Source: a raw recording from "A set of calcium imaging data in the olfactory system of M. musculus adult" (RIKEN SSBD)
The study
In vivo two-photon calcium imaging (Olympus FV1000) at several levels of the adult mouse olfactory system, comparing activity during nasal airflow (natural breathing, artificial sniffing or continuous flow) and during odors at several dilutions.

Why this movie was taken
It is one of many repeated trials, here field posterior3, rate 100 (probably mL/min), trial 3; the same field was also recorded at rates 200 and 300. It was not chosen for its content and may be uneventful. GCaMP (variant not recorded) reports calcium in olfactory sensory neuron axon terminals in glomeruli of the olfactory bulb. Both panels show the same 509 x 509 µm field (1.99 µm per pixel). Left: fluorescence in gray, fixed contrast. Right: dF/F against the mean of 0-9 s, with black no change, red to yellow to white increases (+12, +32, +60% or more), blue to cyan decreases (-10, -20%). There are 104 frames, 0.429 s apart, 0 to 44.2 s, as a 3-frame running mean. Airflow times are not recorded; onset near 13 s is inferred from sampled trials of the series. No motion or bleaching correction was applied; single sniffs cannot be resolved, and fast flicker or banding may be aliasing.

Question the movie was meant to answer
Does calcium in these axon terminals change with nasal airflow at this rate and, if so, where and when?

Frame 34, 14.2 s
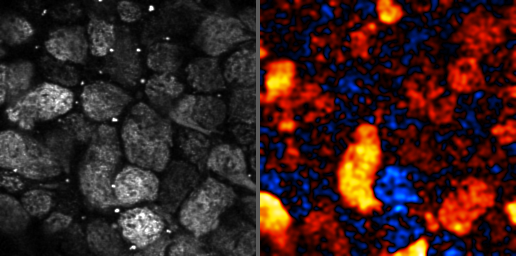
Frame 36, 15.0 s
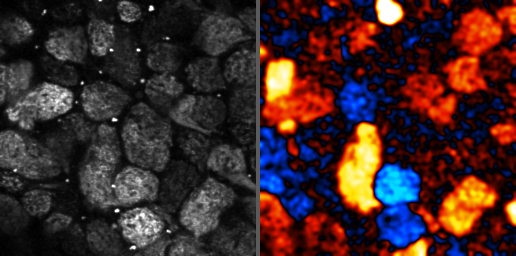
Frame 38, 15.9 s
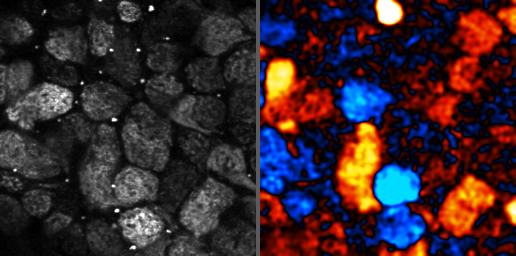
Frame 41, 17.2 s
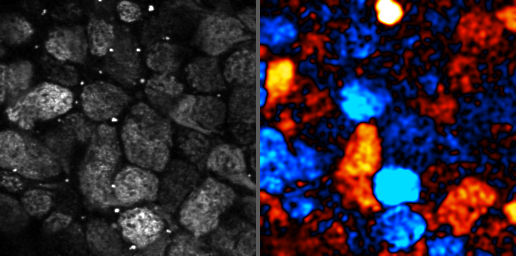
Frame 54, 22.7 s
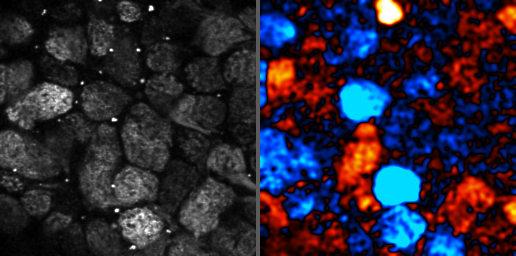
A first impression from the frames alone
Deep, sustained loss of resting calcium fills whole glomeruli during the airflow-timed response. Seen: the compact neighbour darkens by 14.2 s and the round glomerulus by 15.0 s. Both reach the -20% limit, hold there for many seconds with sharp borders, and recover only after the excited channels collapse. The notes report the same losses in every trial compared. Inference: these axon terminals have substantial tonic calcium entry, and the stimulus switches it down in a channel-specific way. A field-wide depth change, bleaching or blood-volume change should not stop at the border with a glomerulus that is gaining signal. Reduced receptor-neuron firing and presynaptic inhibition both remain possible. The background anticipates airflow responses but says nothing of losses this deep.

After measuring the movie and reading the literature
Nasal airflow dims some smell-input clusters, brightens others
When air starts to flow through the mouse's nose, the nerve endings in two input clusters of the olfactory bulb lose about a third of their calcium-sensor light for some ten seconds while a cluster next door gains light, and this happened in all six recordings of that one field, though more weakly for one of the two at the fastest flow.

What is not known comes first: no reference dye, drug, nose recording, breathing trace or second animal is available, so the cause is untested.

Sensory neurons of one receptor type send their axons to one glomerulus, so a change that fills one glomerulus and stops at its edge points to one input channel. Here airflow makes some channels brighter and others darker. The first reader's sighting is real and deeper than the colour panel can show. Compact loses 36-42% in 6 of 6 movies. Round loses 30-34% in 5 of 6 and 17% in the rate-300 movie. The elongated neighbour is up by 25% in the main movie, and the sign flips over about 12 um. All six movies show one field, so this is repetition, not replication. Wider, 7 of 34 segments dim by more than 10% at rate 100, 6 of them in all four trials.

Movement is unlikely: drift is a quarter pixel or less at rate 100, and texture is preserved while brightness scales to about 0.6-0.65 in the three movies seen. Frame averaging and blur soften onsets and borders but cannot make a ten-second loss, which the gray frames show too. One reference went the wrong way: bright puncta fall by a median 3% in the main movie but 7-15% in the others, so part of the weaker, wider dimming may be optical.

A fall below rest needs something to lose, and glomerulus-specific basal activity, lowered by TTX and nostril plugging, is published. The simplest reading is that flow lowers tonic firing of certain sensory neurons (about 50%). Presynaptic inhibition is the main rival (about 30%). Loss does not track excitation within 80-120 um, and Compact barely deepens with rate. But at about 200 um the relation is borderline, and Bright, LeftBig, TopL, Mid and BrightL all dim more at 200 and 300 than at 100, as graded inhibition would give. The slow fall, about 1.7 s, fits either.

At rate 300 Round falls to -34% just after flow ends, as if excitation had hidden the suppression. That is one trial.

The nearest paper opened finds negative responses of lateral-bulb sensory glomeruli to positive pressure change; clean-air decreases in glutamate are also reported. A 2013 paper said inhibited signals had never been seen in receptor terminals; later work reports inhibitory responses to odor there. What remains as new is depth, duration and opposite signs side by side, and the source paper, unread, may already plot them. The observation stands; that the stimulus switches tonic calcium entry down is plausible but unproven.

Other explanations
1. Presynaptic inhibition in the bulb (GABA-B or D2), about 30%. For: fall slower (tau about 1.7 s) than the rise of the gainers (about 0.3 s or less at rate 100); borderline link at about 200 um; graded, wider dimming at 200 and 300, with tissue below -10% rising from 23-27% to 40% and 33%. Against: no link at 80-120 um; the adjacent Mid largely spared at rate 100; Compact barely graded, though it could be saturated. A slow fall is also what calcium clearance and GCaMP unbinding would give. Antagonists needed.
2. Overdrive or depolarization block, about 8%. For: +3% pre-rise in Round. Against: none in Compact or Bright; present at the lowest rate.
3. Excitation and suppression mixed in one glomerulus (modifies 1 or the leading view, not exclusive). For: Round at rate 300 is -17 to -18% during flow and -34% just after; Elongated dips to +9% then returns to about +27%. One of one trial at that rate; 0 of 4 rate-100 trials show a comparable unmasking in Round.
4. Motion, focus, bleaching, blood volume, pH or display, about 7%. Against: small drift, preserved texture, opposite signs across 12 um, recovery, repetition. For: puncta fall by a median 7-15% in five movies, so part of the weaker, wider dimming may be optical; this cannot by itself make a one-third loss with a gaining neighbour. Blood volume and pH need a reference dye.
5. Centrifugal or breathing change at flow onset, about 5%: not testable; selectivity argues against it.

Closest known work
Nearest opened: PMC6768483. Same: mouse OSN glomeruli, clean air and vacuum, with negative signals: lateral-bulb glomeruli respond negatively to positive pressure change; the dorsal bulb does not. Differs: z-scored responses to pressure change, not a sustained third-of-baseline loss beside a gaining neighbour. What is left as new is only the depth, duration and side-by-side opposite signs, if the source paper does not already show them.
PMC8059884 (opened): inhalation occasionally lowers glutamate on mitral/tufted dendrites, attributed to clean air entering the nose. Postsynaptic sensor, phasic.
PMC13116878 (opened): stable glomerulus-specific basal activity, lowered by TTX and nostril plug; no sustained-flow suppression in the passages read.
PMC7335155 (opened): OSN terminals; inhibitory responses to odor easier to detect in glomeruli than in cell bodies; cites Inagaki et al. 2020 on widespread odor inhibition (not opened).
PMC3578271 (opened): odor-inhibited glomeruli; states that such responses had never been observed in receptor axon terminals as of 2013.
Opened without relevant passages: PMC9352350, PMC8369031, PMC10904487. Not in the open collection: PMC7443284, PMC2566846, PMC8260259.

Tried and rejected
Motion or focus: drift 0.25 px or less in the four rate-100 movies; texture kept in the three movies seen. Clipping: bypassed with gray values, under 1% of Compact pixels saturated. Repeated frames: none in those four movies. Averaging: the 3-frame running mean blurs about 1.3 s and the map blur about 4 um; they can soften onsets and borders but cannot create a ten-second loss or opposite signs, which are also visible in the gray frames. Raw, unaveraged data were not available. Offset: negligible. Short-range lateral inhibition: no correlation at 80-120 um, but borderline at about 200 um. Puncta as reference: inconclusive and partly adverse. Automatic segmentation merged some glomeruli, so hand ellipses carry the main numbers. Recovery fits for Elongated, and for Right at 200-300, hit the bound and were dropped. Sub-second order is not relied on. Not rerun after the check, for lack of calls: texture and drift readout at 200 and 300, isolated puncta only, and neighbour tests at 200 and 300.

